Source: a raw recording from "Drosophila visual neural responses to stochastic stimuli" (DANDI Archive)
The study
The authors image neurons of the motion-detection circuit in the optic lobe of living fruit flies viewing visual stimuli. They alter ion channel expression in single cell types to ask how the timing of excitatory and inhibitory inputs relates to the speed tuning of motion detection. Tm3 cells are excitatory medulla inputs to the direction-selective T4 cells.

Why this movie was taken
It is one of many recordings of Tm3 voltage signals, here from a female control fly with no manipulation listed (Tm3_ArcLD); other flies carry RNAi against the channels cacophony or slowpoke in Tm3. The single greyscale panel is two-photon fluorescence (930 nm excitation) of ArcLight, a voltage indicator that dims slightly on depolarisation. The clip covers 0 to 59.69 s in 195 frames, each averaging 4 raw frames (4411-5190 of 10060). Times assume 13 Hz; the series header says 3 Hz, taken to be an error. Averaging and 1 px smoothing limit fast detail. Frames appear already motion-corrected, which can leave black margins and jumps; bleaching is uncorrected. Contrast is fixed. Scale, orientation and the stimulus during this clip are not recorded. Horizontal stripes or uniform flicker are probably stray stimulus light. Voltage signals may be too small to see, and the clip was not chosen for any event.

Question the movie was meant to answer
How does the membrane voltage of control Tm3 neurons vary over time during visual stimulation, for comparison with flies whose Tm3 ion channels are altered?

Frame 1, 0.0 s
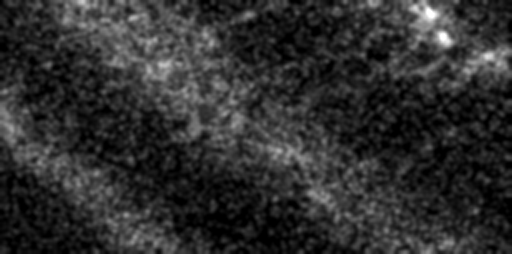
Tm3 neurons are columnar relay cells of the fly's visual system. From other work, their cell bodies lie outside the medulla; each sends a neurite through it, branching in outer layers that receive lamina input, chiefly from L1, and in deep layers around M9-M10 where it contacts T4 dendrites, before ending in the lobula. L1 releases less glutamate when light rises, and Tm3 depolarises. Lifting of inhibition through the glutamate-gated chloride channel GluClα contributes, but knocking GluClα down in Tm3 alone leaves its light responses intact, so GABA-gated inhibition and parallel pathways share this sign inversion (PMC6845231). Tm3 then releases acetylcholine onto T4, which compares this excitation with differently timed inputs to detect motion. Cacophony carries calcium current and slowpoke carries calcium-activated potassium current; this control fly is the baseline with both left intact.

ArcLight in the Tm3 membranes marks two broad, roughly parallel bands separated by a much dimmer zone. These are probably layers where arbors from many neighbouring columns overlap, with only thin neurites crossing between, though the layers cannot be named without orientation. The close-up shows patches rather than separable single cells, and one frame cannot tell dense arbor from photon noise. The few brightest spots, off the bands, could be dense neurites, cell bodies or indicator aggregates. ArcLight brightness also depends on expression, so one frame gives no resting voltage; only dimming or recovery at the same arbor will report it.

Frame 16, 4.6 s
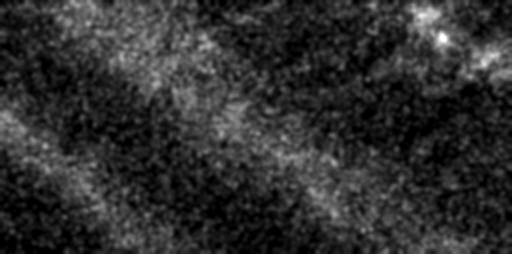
The Tm3 population shows no resolvable voltage swing over these 4.6 s: ArcLight in both layers stays at about the same level, with no dimming or recovery that outlasts the flicker between neighbouring frames. This does not mean the neurons are silent. In other work, medulla neurons such as Tm3 signal largely with graded potentials, and ArcLight reports these as changes of only a few percent, often shorter than the roughly 0.3 s averaged into each frame. If the stimulus varies across the eye, neighbouring columns could also depolarise and hyperpolarise at different moments and cancel within a layer.

The finest patches in the layers rearrange from frame to frame and are photon noise. Averaged over the interval, though, coarser clumps keep their places within the broader layer, so they are real structure, probably dense or columnar arbors. The same averaging brings out a thin process ending at a compact spot on the broader layer's edge, and several finer threads fanning from the brightest spots toward that layer. This makes neurites, probably of Tm3, the best reading of those spots, with brighter swellings or bundles among them.

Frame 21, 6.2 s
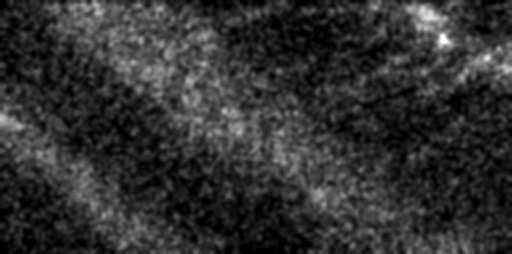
The Tm3 population again shows no voltage change that can be told from noise: ArcLight in both layers keeps its level, with no dimming shared across a layer or held over several frames. Both layers are about 4% bright at 6.2 s, but the tissue-free background rises about 8% in the same frame, so stray light or detector noise is a better reading than hyperpolarisation.

A compact spot at the edge of the broader layer flares at 5.2 s and is weaker but still present in the following frames. Its flicker is no larger than photon noise would give, so it reports a fixed concentration of labelled membrane and not hyperpolarisation. A faint thin process meets the layer at that spot, clearest around 5.5 s, and is probably a Tm3 neurite joining its arbor, with the spot as a branch point or swelling. The bright structures off the layers look partly elongated and strand-like, which favours neurites over aggregates.

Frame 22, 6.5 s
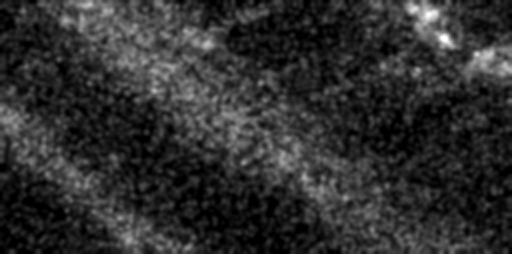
The Tm3 neurons show no resolvable voltage change over this single 0.3 s step: ArcLight holds its level along both layers, with no dimming shared by neighbouring columns. A graded depolarisation of a few percent in individual arbors would be lost in the photon noise here, so the cells could still be responding.

The compact spot at the edge of the broader layer, where the faint thin process runs in, brightens again as it did at 5.2 s. The rise is within frame-to-frame noise, and hyperpolarisation confined to one such point is unlikely. Its recurrence at one fixed place, beside the process, supports a real structure, probably a branch point or swelling of a Tm3 neurite. The brightest structure off the layers again looks like a short strand, which modestly supports a neurite, though closely spaced aggregates remain possible.

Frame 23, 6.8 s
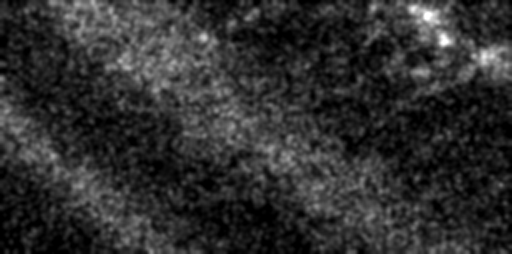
The Tm3 population still shows no resolvable voltage change: ArcLight keeps a similar level along both layers, and the patches that dim or brighten within the broader layer do so independently, as photon noise would, rather than together as a shared depolarisation would.

The compact spot at the edge of the broader layer, beside the faint process, is still there in this second consecutive frame, although the process itself now breaks into a few dots. That persistence strengthens the case for a real structure, probably a varicosity or branch point of a Tm3 neurite where more labelled membrane is packed together. A steady spot like this reports membrane density or expression, not hyperpolarisation.

Off the layers, the brightest strand looks more like two separate beads, and a faint thread seems to run from the neighbouring bright patch toward the broader layer. Beaded neurites would fit, but one noisy frame cannot establish the connection, and aggregates remain possible.

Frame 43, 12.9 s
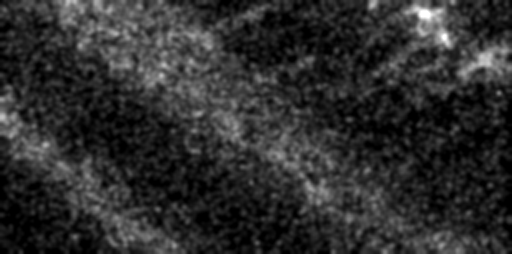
The Tm3 population again shows no resolvable voltage change across these 6 s: ArcLight holds a similar level in both layers, with no dimming shared along a layer or sustained for seconds. Slow, synchronous depolarisation large enough to stand out is therefore unlikely, but brief or column-specific graded responses of a few percent could still be hidden.

The beads off the layers dim together by about 9% at 12.0 s, for one frame, while the broader layer stays within 1% of its usual level. The inner bead loses peak brightness and sharpness but little of its total light, so smearing by slight movement is more likely than depolarisation.

The compact spot where the thin process meets the broader layer looks weak in some frames, but averaged over the interval it is as distinct as before. It therefore remains a steady structure, probably a varicosity or branch point. The same average shows the thin process and several roughly parallel threads from the beads and their neighbouring patch toward the layer, which strengthens the case for Tm3 neurites.

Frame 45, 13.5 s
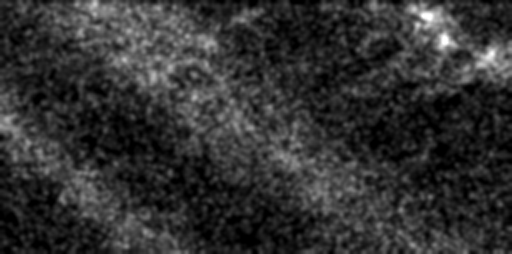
The Tm3 neurons show no resolvable voltage change over these 0.6 s. ArcLight keeps a similar overall level in both layers, and the clumps within the broader layer brighten and fade independently rather than dimming together as a shared depolarisation would. That layer looks more diffuse by 13.5 s, with a dense clump partway along it less distinct. Since the signal seems spread out rather than lost, slight tissue movement or noise explains this better than depolarisation of those arbors.

A clump at the outer edge of the broader layer, on the side facing the bright structures, recurs at all three times and is probably a locally dense Tm3 arbor. The bright strand off the layers again resolves into two beads, as at 6.8 s; the outer one is weaker at 13.2 s and recovers by 13.5 s. Their recurrence supports two real swellings or closely spaced structures, but does not separate a beaded neurite from aggregates.

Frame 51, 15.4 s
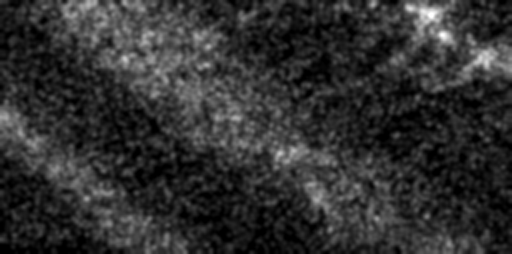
The Tm3 population still shows no resolvable voltage change over these 1.9 s: no dimming spreads across neighbouring columns or lasts from frame to frame. The broader layer is about 5% bright at 14.2 s, its highest frame here, which would be the direction of hyperpolarisation. However, the narrower layer dips slightly in that frame while the tissue-free background rises about 8%, so stray light or detector noise is likelier. Any graded responses remain hidden in photon noise, by averaging, or by columns responding at different times.

The clumps partway along the broader layer, diffuse at 13.5 s, are distinct again by 15.4 s. This fits dense arbors seen through noise or slight movement better than depolarisation followed by recovery. The compact spot at the layer's edge near the thin process shows a sharp point at 14.8 s, but the spot as a whole is no brighter, so it reports no voltage change.

Off the layers, the two beads recur throughout while their relative brightness varies. The neighbouring patch extends a faint strand toward the broader layer, clear again at 15.4 s. Its recurrence strengthens the case for a neurite, probably Tm3, although it is not seen to reach the arbors.

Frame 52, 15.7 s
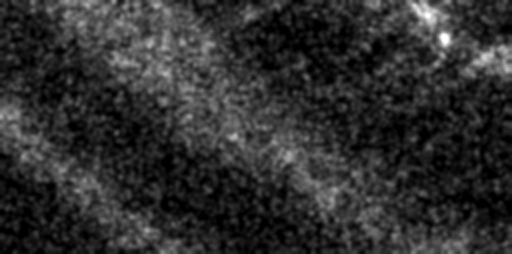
The Tm3 neurons show no resolvable voltage change over this 0.3 s step. ArcLight keeps a similar level along both layers, and within the broader layer small patches fade while others appear nearby, without the shared dimming expected if neighbouring columns depolarised together. The dense clumps partway along that layer soften again but stay roughly in place. They are probably real arbors, but how distinct they look in any one frame says little about their voltage.

Off the layers, the bead nearer the neighbouring patch becomes about 15% brighter and more compact, while the other bead and that patch hardly change. A rise confined to one bead, no larger than its usual frame-to-frame flicker, fits photon noise better than a common voltage signal. The strand running from the patch toward the broader layer is barely traceable in this frame, so its link to the Tm3 arbors remains unproven.

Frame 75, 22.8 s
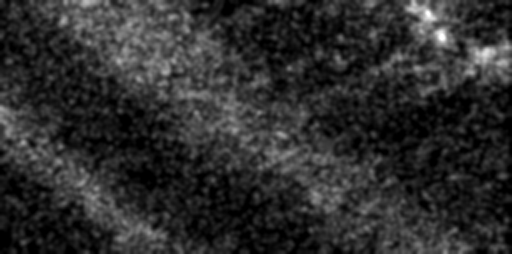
The Tm3 population still shows no resolvable voltage change over these 7 s: ArcLight stays at a similar level in both layers, with no dimming that spreads along a layer or lasts across successive views. Bright points within the broader layer at 18.2 s and at its inner edge at 20.3 s fall on clumps that hold their place throughout the interval. They are therefore probably dense arbors caught in a bright, noisy frame, not hyperpolarisation. Any slow, shared depolarisation is again too small to see, while brief or column-specific graded responses remain possible.

The anatomy is clearer. Off the layers, the two beads persist while their relative brightness varies. Faint threads recur at 18.2 and 20.3 s and form at least two short strands by 22.8 s. Averaged over the interval, they become a fan of thin, roughly parallel processes running from the beads and the neighbouring patch toward the broader layer, and at least one thread, beside the thin process, meets it. This supports neurites, probably of Tm3, whose coming and going in single frames is mostly photon noise. The strand from the patch itself still fades short of the layer.

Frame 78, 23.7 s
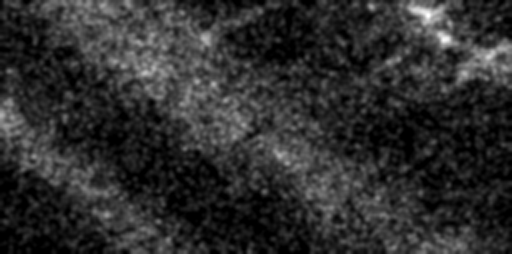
The Tm3 population shows no resolvable voltage change over this 0.9 s: ArcLight keeps a similar level in both layers, and no dimming spreads across neighbouring columns. A clump near the inner edge of the broader layer stays bright from 23.1 to 23.7 s while its fine texture changes, which fits a dense Tm3 arbor under photon noise better than local hyperpolarisation.

The compact spot on the opposite edge of that layer strengthens from 23.1 to 23.7 s, with the thin process running away from it and already faintly traceable at 23.4 s. It is brighter than its surroundings in all three frames, as it has been before, and the change is within photon noise. A Tm3 branch point or varicosity that stays in place is therefore the simplest reading.

Off the layers, faint signal now bridges the beads and the neighbouring patch, modestly favouring a beaded neurite over separate aggregates. Of the threads toward the broader layer, one short strand remains clear.

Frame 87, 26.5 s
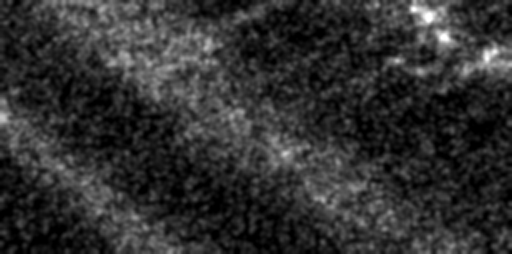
The Tm3 population shows no resolvable voltage change over these 2.8 s: ArcLight keeps a similar level along both layers, and no dimming is shared by neighbouring columns or held from frame to frame. The dense clump partway along the broader layer stands out at 23.7 s, softens, and is distinct again by 26.5 s while its surroundings keep their level, so it still fits a dense arbor seen through noise better than a local voltage response.

The thin process meeting the broader layer is traceable in most frames, and the spot where it arrives is strong at 24.0, 25.2 and 25.8 s and weakest at 25.5 s. Such rapid swings at a fixed place are within photon noise, and further support a Tm3 neurite with a branch point or swelling there.

Off the layers, the inner bead is round and isolated at 24.0–24.6 s, then joined to the outer one by faint signal at 25.2 s. The neighbouring patch resolves into a curved strand at 25.5–25.8 s, and threads reach toward the broader layer at 25.2 s. Averaged over the interval, these threads form the same fan of thin processes as before, which favours neurites over aggregates without tracing any one to a single arbor.

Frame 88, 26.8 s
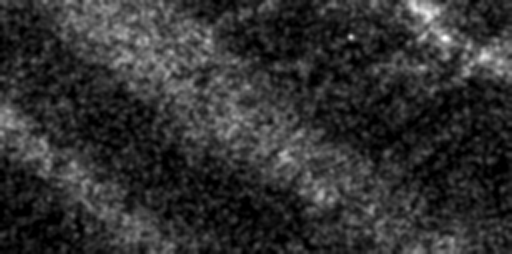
The Tm3 population shows no voltage change that can be trusted over this 0.3 s step. ArcLight looks slightly fuller and more even along the broader layer, which would be the direction of a shared hyperpolarisation. However, the beads, the neighbouring patch and the threads off the layers soften in the same frame. A small focus shift, or movement among the averaged raw frames, explains all of this more simply, and a real voltage change would have to outlast this frame.

The dense clump partway along the broader layer stays in place, and a second one farther along the layer becomes clearer, so both are probably dense arbors. The thin process and the spot where it meets the layer are less distinct, as expected for a fine neurite leaving focus. Faint signal again joins the beads toward the patch, modestly favouring a beaded neurite. A lone bright point between the layer and these structures is new and probably noise.

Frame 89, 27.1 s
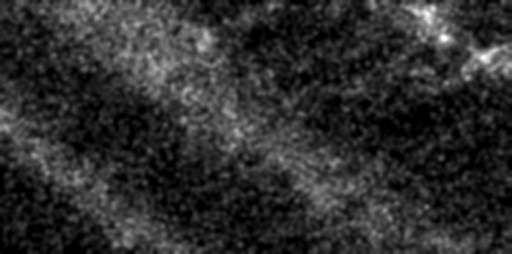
The Tm3 population shows no voltage change that can be separated from movement over this 0.3 s step. The slight fullness of the broader layer at 26.8 s has not lasted: ArcLight there falls by about 4%, back to its usual level, and the middle stretch looks thinner on the side facing the beads. Dimming is the direction of depolarisation, but this is a return to the usual level after a single bright frame. The beads also remain soft and dimmer than usual, so slight movement probably still affects this frame and no neural response is needed.

The compact spot at the layer's edge shows as a short, two-part clump, with the thin process faintly traceable away from it. Its strength at this fixed place again supports a Tm3 branch point or swelling. The two dense clumps farther along the layer soften, so their clarity still says little about voltage.

The patch off the layers now looks forked, favouring branching neurites over aggregates. The lone bright point is gone, as expected of noise.

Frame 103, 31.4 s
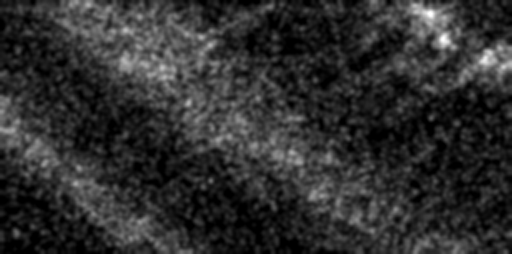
The Tm3 population shows one brief shared dimming but no sustained voltage change over these 4.3 s. At 27.4 s ArcLight falls about 4% in both layers together, the direction of depolarisation. The beads and even the tissue-free background fall by a similar amount, and all recover in the next frame, so a change in light or detection is likelier than a neural response. One middle stretch of the broader layer averages about 5% low from 27.1 to 28.9 s, which noise alone would often produce in one of several stretches. A bright point inside the broader layer at 28.6 s is gone by 29.2 s, so it does not report hyperpolarisation.

The thin process is traceable at most times and by 31.4 s runs almost unbroken to the compact spot on the broader layer's edge, good evidence that a neurite, probably of Tm3, joins these arbors. A faint line also leaves the layer's opposite edge into the dim zone at 31.4 s. It could be a neurite crossing between layers, but one noisy frame cannot show that.

Off the layers, both beads weaken by about 14% at 29.2 s and recover in the next frame while the layers hold steady, which favours slight movement over depolarisation. The forked patch becomes a curved strand, so its branching is uncertain.

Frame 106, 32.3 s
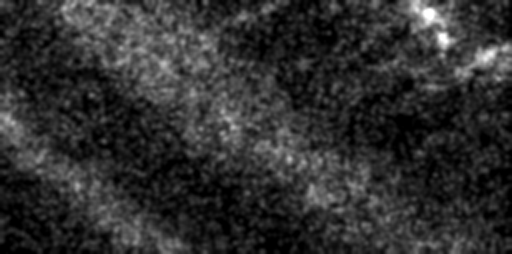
The Tm3 population shows no resolvable voltage change over this 0.9 s: ArcLight keeps a similar overall level in both layers, with no dimming shared by neighbouring columns. Within the broader layer, a clump distinct at 31.4 s spreads into its surroundings while another, farther along, sharpens by 32.3 s. Such unrelated local changes fit dense arbors seen through noise and slight movement better than a voltage response.

The faint line I noted entering the dim zone at 31.4 s is not clear in the following frames, but a process that faint would be lost in single frames anyway, so a neurite crossing between layers is neither shown nor excluded. The thin process persists in short segments, and the loss of its last stretch here is within photon noise.

Off the layers, the outer bead brightens by 32.0 s and the inner one only by 32.3 s. Brightening is the direction of hyperpolarisation, but the layers and the neighbouring strand do not clearly share it, so noise or sharper focus on two swellings is likelier.

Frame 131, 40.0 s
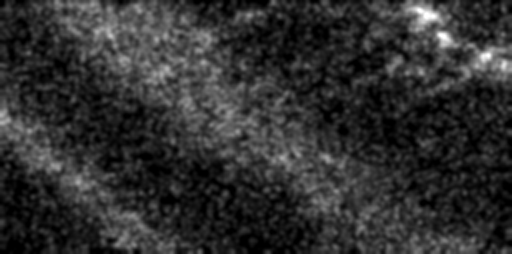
The Tm3 population shows no resolvable voltage change over these 7.7 s: ArcLight keeps a similar level along both layers, with no dimming that spreads across neighbouring columns or persists. A bright line along the inner edge of the broader layer at 33.5 s is gone by 34.8 s, so it reports neither a neurite nor hyperpolarisation. The beads dim about 10% at 33.2 s, for about one frame, while the broader layer holds. Brief or column-specific graded responses could still be hidden.

The thin process again reaches the broader layer almost unbroken at 34.8 s, as at 31.4 s, strengthening the case that it joins these arbors. It looks broken in other frames, such as 40.0 s, but averaged over the interval it is continuous to the spot on the layer's edge. A strand from the patch off the layers runs toward the same side of that layer at 34.8 s and more clearly at 40.0 s, one of several roughly parallel threads in the average. Such alignment would suit Tm3 neurites of different columns.

By 40.0 s the outer bead is elongated, the patch resolves into two spots, and faint signal links it to the inner bead. This favours a chain of beaded neurites over aggregates.

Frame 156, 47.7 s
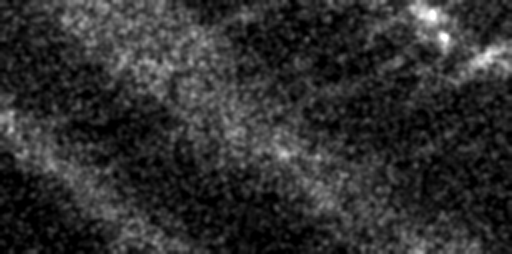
The Tm3 population shows no resolvable voltage change over these 7.7 s: ArcLight keeps a similar level along both layers, and the clumps within the broader layer shift in texture without a dimming that neighbouring columns share. The tissue-free background jumps by about 17% for one frame at 47.4 s, while the broader layer does not rise with it, so this is probably stray light and not a Tm3 response. The dense clump partway along the layer is distinct at 42.5–43.7 s, softens, and stands out again at 47.7 s, still fitting a dense arbor seen through noise. Two sharp points near the layer at 41.2 s last one frame and carry no voltage information.

The anatomy looks increasingly columnar. The thin process is traceable toward the layer's edge at 41.2 s and faintly later. The patch off the layers becomes an elongated strand by 47.7 s, with faint signal continuing in its direction toward the broader layer. Averaging the interval shows further thin processes between the thin process and that strand, and another beyond the strand, all heading for the same layer. Several roughly parallel processes approaching one layer would suit Tm3 neurites from different columns, though individual cells cannot be traced. Both beads persist, again without a shared voltage-like change.

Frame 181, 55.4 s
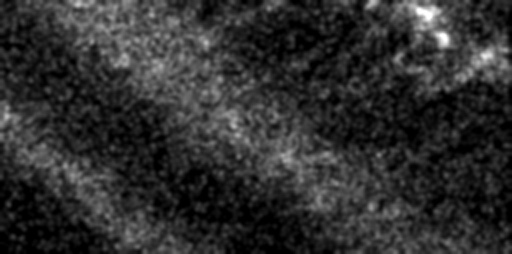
The Tm3 population shows no resolvable voltage change over these 7.7 s. ArcLight keeps a similar level along both layers, with no dimming that neighbouring columns share or that persists. The dense clump partway along the broader layer recurs at nearly the same place, diffuse at 52.9 s and compact again by 55.4 s, which still fits a dense arbor seen through noise and slight movement better than a graded response.

The compact spot at the layer's edge is strong at 50.2, 52.9 and 55.4 s and weaker at 51.7 and 54.2 s, but it never disappears. Its brightness does not rise and fall with, or opposite to, that of the thin process, so the two are not trading places at different depths. Both are best read as one fixed arrangement, a neurite meeting a swelling or branch point, sampled with photon noise.

Off the layers, both beads persist. The neighbouring patch is compact at 54.2 s and strand-like again by 55.4 s. Averaged over the interval, it tapers into a thread that points at the broader layer and fades before reaching it, which favours a neurite but leaves that link unproven.

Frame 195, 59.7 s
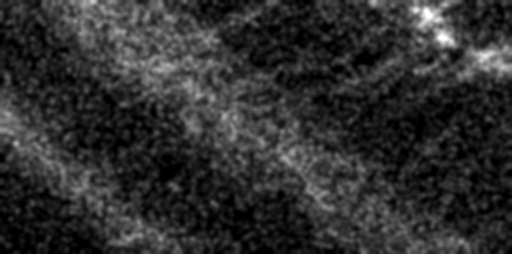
The Tm3 population ends the clip much as it began, with no resolvable voltage change over these 4.3 s: ArcLight keeps a similar level along both layers, with no dimming that neighbouring columns share or that persists. Both layers are about 1% dimmer than in the first seconds, a gradual loss that fits bleaching or slow drift better than a held depolarisation. A thin line along one edge of the broader layer at 59.1 s is gone by 59.7 s, so it is probably noise. The inner bead loses peak brightness and sharpness at 58.2 s, the outer one barely changes, and both recover within a frame or two while the layers hold steady. This favours smearing by slight movement over depolarisation.

At 59.7 s the thin process runs almost unbroken to the broader layer. Faint strands from the side of the neighbouring patch run roughly parallel to it, supporting Tm3 neurites of different columns, though none can be followed into a single arbor.

The minute therefore argues against large, slow, synchronous swings, not against graded responses. A dimming of about 3% shared across the broader layer for 2 s would have stood out. Smaller, faster or column-specific responses would probably need averaging within each arbor and over stimulus repeats.

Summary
Tm3 neurons carry brightness signals through the medulla to T4. In other work, light makes L1 release less glutamate and Tm3 depolarises, through combined lifting of glutamatergic and GABAergic inhibition rather than one synapse (PMC6845231). Tm3 then releases acetylcholine, which T4 combines with differently timed inputs to detect motion. Cacophony and slowpoke, both intact in this fly, could shape that timing.

ArcLight marks two roughly parallel layers, probably overlapping arbors from many columns, with a dim zone between them. From 0 to 59.7 s both layers hold their level to within 1.6% (broader) and 2.6% (narrower) frame to frame, with no rhythm and no dimming that persists. One-frame excursions of about 4–5%, such as the rises at 6.2, 14.2 and 26.8 s and the fall at 27.4 s, come with changes in tissue-free background or blur of fine structures, so they are probably light, noise or movement. The layers also fade by about 1–2% over the minute while the beads and neighbouring patch brighten by about 4–5%, which suits bleaching plus slow focus drift.

The clearest gain is anatomical. A thin process ends at a compact spot on the broader layer's edge, and a fan of finer threads runs from the beads and patch toward that layer. All are present throughout; their coming and going in single frames is mostly photon noise.

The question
This movie does not show how control Tm3 voltage varies during stimulation, but it sets a limit. A dimming of 3% shared across the broader layer for about 2 s would almost always have been detected, and none appears. Once the background is accounted for, the two layers do not vary together, as a voltage signal shared through the same cells should make them do. ArcLight changes by about 40% for a 100 mV step in cultured cells, with less sensitivity near rest (PMC10823906), so a shared depolarisation of around 10 mV or somewhat more could still be missed. Responses shorter than the roughly 0.3 s averaged into each frame, and opposing signals in neighbouring columns, would also be hidden. Without the stimulus record and a comparison with channel-knockdown flies, no timing or effect of cacophony or slowpoke can be inferred. Traces from each arbor, aligned to the stimulus, might recover the responses.

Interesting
First, several thin processes run roughly parallel on the side of the broader layer away from the other layer, and averaging the whole clip also reveals at least one very faint process crossing the dim zone between the layers. I am confident they are neurites, probably Tm3 since these carry the indicator, but less sure that each belongs to a different column. They could be fibres from the cell bodies or axons leaving toward the lobula, depending on orientation. A high-resolution stack with sparse labelling would test this.

Second, the beads dim for single frames without the layers, by about 9% at 12.0 s, 14% at 29.2 s and 10% at 33.2 s. Slight movement or noise is likeliest: at 12.0 s the inner bead lost sharpness rather than total light, although 29.2 s was a true loss of light. Compartment-specific voltage is possible but not needed. A voltage-insensitive red membrane marker imaged alongside would separate the two, and the stack would show whether the beads are neurite swellings, bundles or cell bodies.

Third, dense clumps hold fixed places along the broader layer through the whole minute, and their flicker is no larger than photon noise. They are real, and may be columnar arbors or uneven expression. A column marker would test their spacing, and mapping receptive fields clump by clump would test their function.

